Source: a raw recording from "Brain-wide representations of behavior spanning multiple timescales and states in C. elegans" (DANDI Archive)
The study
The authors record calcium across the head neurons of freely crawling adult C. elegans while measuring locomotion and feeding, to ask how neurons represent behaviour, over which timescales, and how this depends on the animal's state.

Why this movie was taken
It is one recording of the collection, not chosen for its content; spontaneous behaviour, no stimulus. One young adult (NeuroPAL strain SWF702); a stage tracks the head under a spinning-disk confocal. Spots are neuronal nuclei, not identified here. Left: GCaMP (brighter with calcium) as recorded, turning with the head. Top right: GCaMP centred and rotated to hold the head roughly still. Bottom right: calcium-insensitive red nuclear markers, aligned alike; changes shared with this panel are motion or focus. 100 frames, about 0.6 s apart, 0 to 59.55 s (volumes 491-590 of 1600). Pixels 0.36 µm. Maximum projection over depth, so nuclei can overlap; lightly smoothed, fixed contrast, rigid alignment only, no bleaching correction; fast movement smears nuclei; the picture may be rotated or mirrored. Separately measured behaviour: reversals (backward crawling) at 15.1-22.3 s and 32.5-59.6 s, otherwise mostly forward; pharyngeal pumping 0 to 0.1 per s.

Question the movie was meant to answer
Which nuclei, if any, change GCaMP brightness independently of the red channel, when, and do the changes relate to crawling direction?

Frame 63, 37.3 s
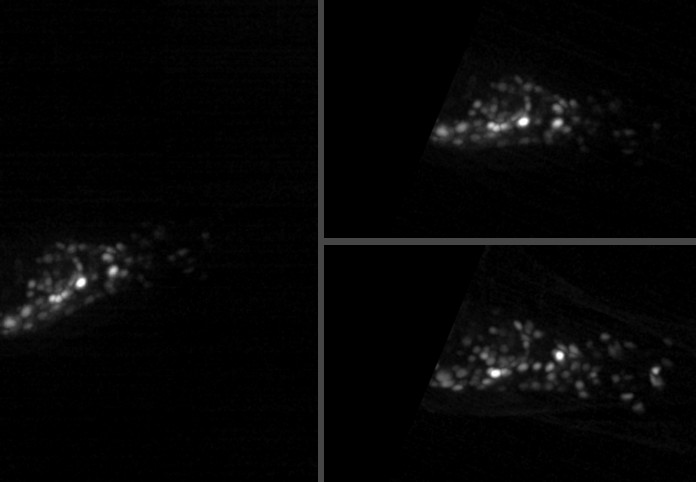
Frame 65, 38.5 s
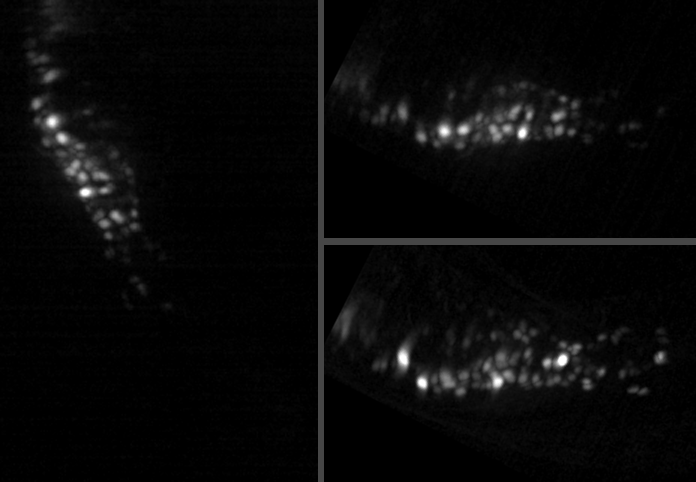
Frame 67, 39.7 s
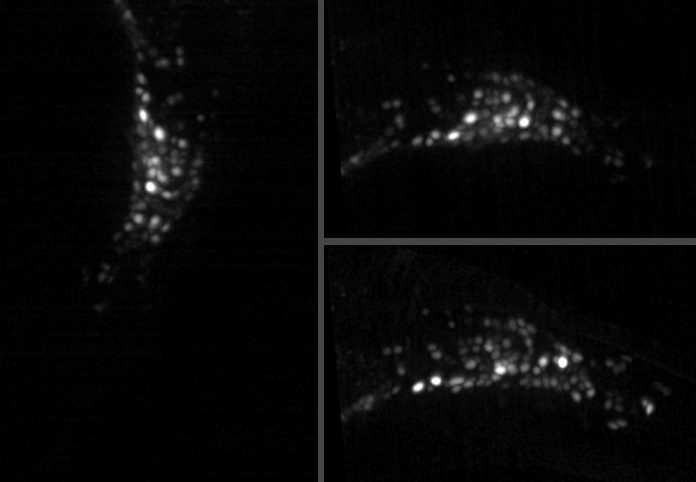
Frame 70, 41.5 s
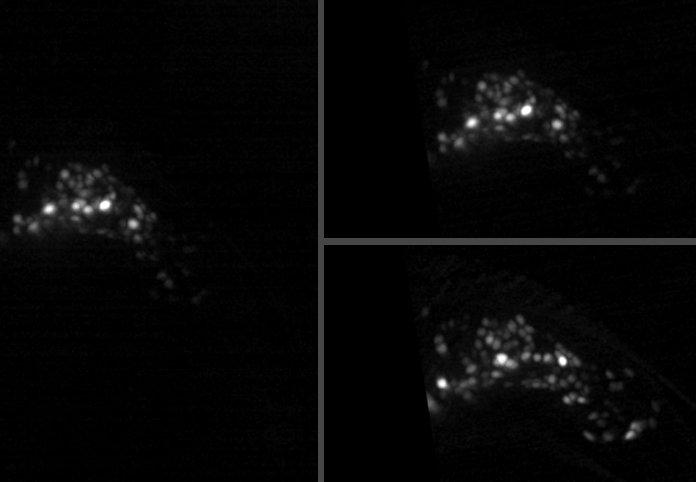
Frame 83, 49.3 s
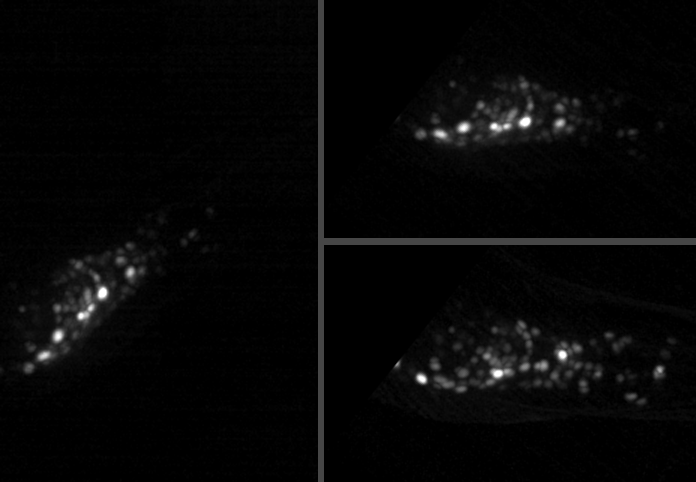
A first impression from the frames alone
A posterior pair lights up only in the long reversal and may be a left-right pair. Seen: both are bright by 38.5 s with moderate red and stay bright in every well-focused view to 59.5 s. The same region looked ordinary in forward crawling and in the 7 s first reversal. They nearly touch at 39.1, 50.5 and 57.7 s and separate at 40.3, 45.7, 52.3 and 59.5 s, repeatedly with posture, as the neighbouring bright red nuclei also rearrange. Inference: two co-active cells that separate as the head turns could be the left and right members of one class, recruited only when a reversal persists. Candidates in this region include reversal-linked ventral or retrovesicular neurons, but identity is unknown. The onset falls in a blurred stretch.

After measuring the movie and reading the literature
A nucleus brightens gradually while the worm reverses
In one worm, one of two nuclei that seemed to light up only in a long backward crawl was already brightening slowly in the shorter one before it (2 of 2 reversals), so for that nucleus the difference between the two reversals is one of degree, not on or off.

What the claim needs and lacks comes first. Sidedness needs depth, identity needs NeuroPAL colours, and a rule about reversal length needs many reversals; none is available. A cross-prediction test that could be run failed: a leaky integrator fitted to one reversal does not predict the other (R2 0.25 and -4.2). So I do not claim that the nucleus counts time.

What is seen. Two posterior nuclei become very bright in the long reversal (2 of 2). The reader thought both were ordinary in the short reversal. For the nucleus inside the ganglion (P1) that is wrong. It has its own red spot and was followed in 62 frames. GCaMP/red is 0.48 in forward crawling, climbs to about 1.1 by the end of the first reversal, falls to 0.57 by 30 s, and climbs to about 2.0 in the second. Red varies threefold with posture, so equal-red frames were compared: 0.52 forward, 1.06 first reversal, 0.60 later forward, 1.98 long reversal, four frames each. Among 32 registered nuclei the median does not rise, and only P1 rises strongly in both reversals.

The nucleus on the file (P2) is uncertain. It cannot be separated before 37 s; the brightest file nucleus gives an upper bound of 0.81 in the first reversal against 1.3-1.5 later. It may be more selective for the long one, though a registered point on the file rises 1.46-fold in the first. Its intermittent dimming is shared with red.

Against a pure duration reading: at equal elapsed times the second reversal runs higher; another nucleus, (182,90), responds mainly in the first, so the two reversals may differ in kind. The brightest ganglion nucleus is also slow and lingers into forward crawling, so slowness is not unique and may partly reflect nuclear calcium.

Could the processing have made it? Maximum projection can overlay nuclei and hides side; clipping lowers the plateau (18 of 62 frames); the 60 s excerpt holds two reversals, the second without its end. None explains the equal-red rise.

Other worms: 2 of 5 movies have slow reversal-following nuclei above a coarse null, 1 does not exceed it, 2 have none. They cannot be matched to P1 or P2.

Nearest opened paper: PMC8439659, with neurons active in some instances of a motif. The source paper was not readable; its stated subject is timescale. What is left is one unidentified nucleus in one worm, graded rather than exclusive to long reversals.

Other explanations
1. Recruitment only in long reversals. P1: against, since it doubles in the short one; for, 1.57 vs 1.10 at equal time. About 8%. P2: for, upper bound 0.81 in the short reversal against 1.3-1.5 later; against, early P2 cannot be isolated. About 45%.

2. A graded response that differs between reversals (drive strength, recent history, or the long reversal being a different kind) rather than elapsed time. For: no transfer of the fit and higher values at matched times. Against: nothing in this clip. About 45% for P1.

3. Left and right members of one class. Coincident bright phase is for it; separation varying with posture is equally expected from bending; red levels differ (about 440 vs 600, the latter contaminated). Needs depth; cannot be run here. About 25%.

4. Focus, depth, or an overlapping nucleus in the maximum projection. For: red varies threefold, and within the forward and long-reversal phases the ratio runs opposite to red (rank correlation -0.78 each; part of the latter is clipping). Against: the red-matched comparison. Overlap of a bright cell above or below P1 is possible, but it would have to stay over P1 across many postures. About 5%.

5. Clipping. Flattens the plateau and lowers peak ratios; cannot make the rise. Excluding clipped frames leaves 2.00 after 39 s but only 8 frames.

6. Slow nuclear calcium or indicator kinetics shaping the ramp. Not excluded; about 25% as a main contributor. The nearby ganglion nucleus reaches half-rise about 3 s earlier in the long reversal, but it too is slow (best tau 8 s, r 0.76) and stays high in forward crawling (1.45 at 25.9 s, 1.10 at 29.5 s), so it is a weak fast control.

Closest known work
Nearest opened: PMC8439659 (passages read). Same: whole-brain recording in moving worms, reversal-tuned neurons, and neurons that contribute to some instances of a motif but not others. Differs: in the passages read AVA rises sharply in most backward bouts; no gradual rise in a posterior ventral nucleus compared between a short and a long reversal.

PMC14 others opened in passages: PMC7014571: SMD activity promotes reversal termination and silencing it lengthens reversals; no such ramp in the passages read. PMC13277833: ADA, AVH and PVQ integrate aversive stimuli over seconds to minutes; integrates sensory input, not reversal time. Abstract only: PMC5965667, FLP-18 and AVA set reversal length.

Left as new: one unidentified nucleus in one worm with a graded, slow signal in 2 of 2 reversals.

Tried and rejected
- Cross-prediction of the leaky integrator between reversals: failed (R2 0.25 and -4.2). The in-sample fit (R2 0.90) is therefore description only.
- Circular-shift null for the count of slow nuclei (17 shifts): main 2 real, null mean 0.5, max 2, 6% of shifts reach 2, so not convincing in the main movie; see the repeats field.
- In rec_16049385 two ventral nuclei ramp over the 11-13 s reversals. One, (157,124), is flat through the 1.2 s reversal; the other, (152,145), is noisy there (0.45-0.81), so it does not show indifference to short reversals.
- Automatic registration for P2: it lands on a saturated red neighbour in many frames, discarded; P1 auto vs manual r 0.83. A registered point on the file, (138,136), rises 1.46-fold in the first reversal and 1.92-fold late, which speaks mildly against P2 being silent in the first.
- Anterior reversal nucleus near (230,125) as control: window caught low-red cells, unusable.
- A fast reversal-onset nucleus: best r 0.59, not used. One registered nucleus, (182,90), rises 2.45-fold in the first reversal but only 1.16-fold late, so the two reversals differ in other cells too.
- Pair geometry as a left-right test: bend and roll cannot be separated.
- Tests that could not be run: depth, NeuroPAL identity, the rest of the 1600 volumes.

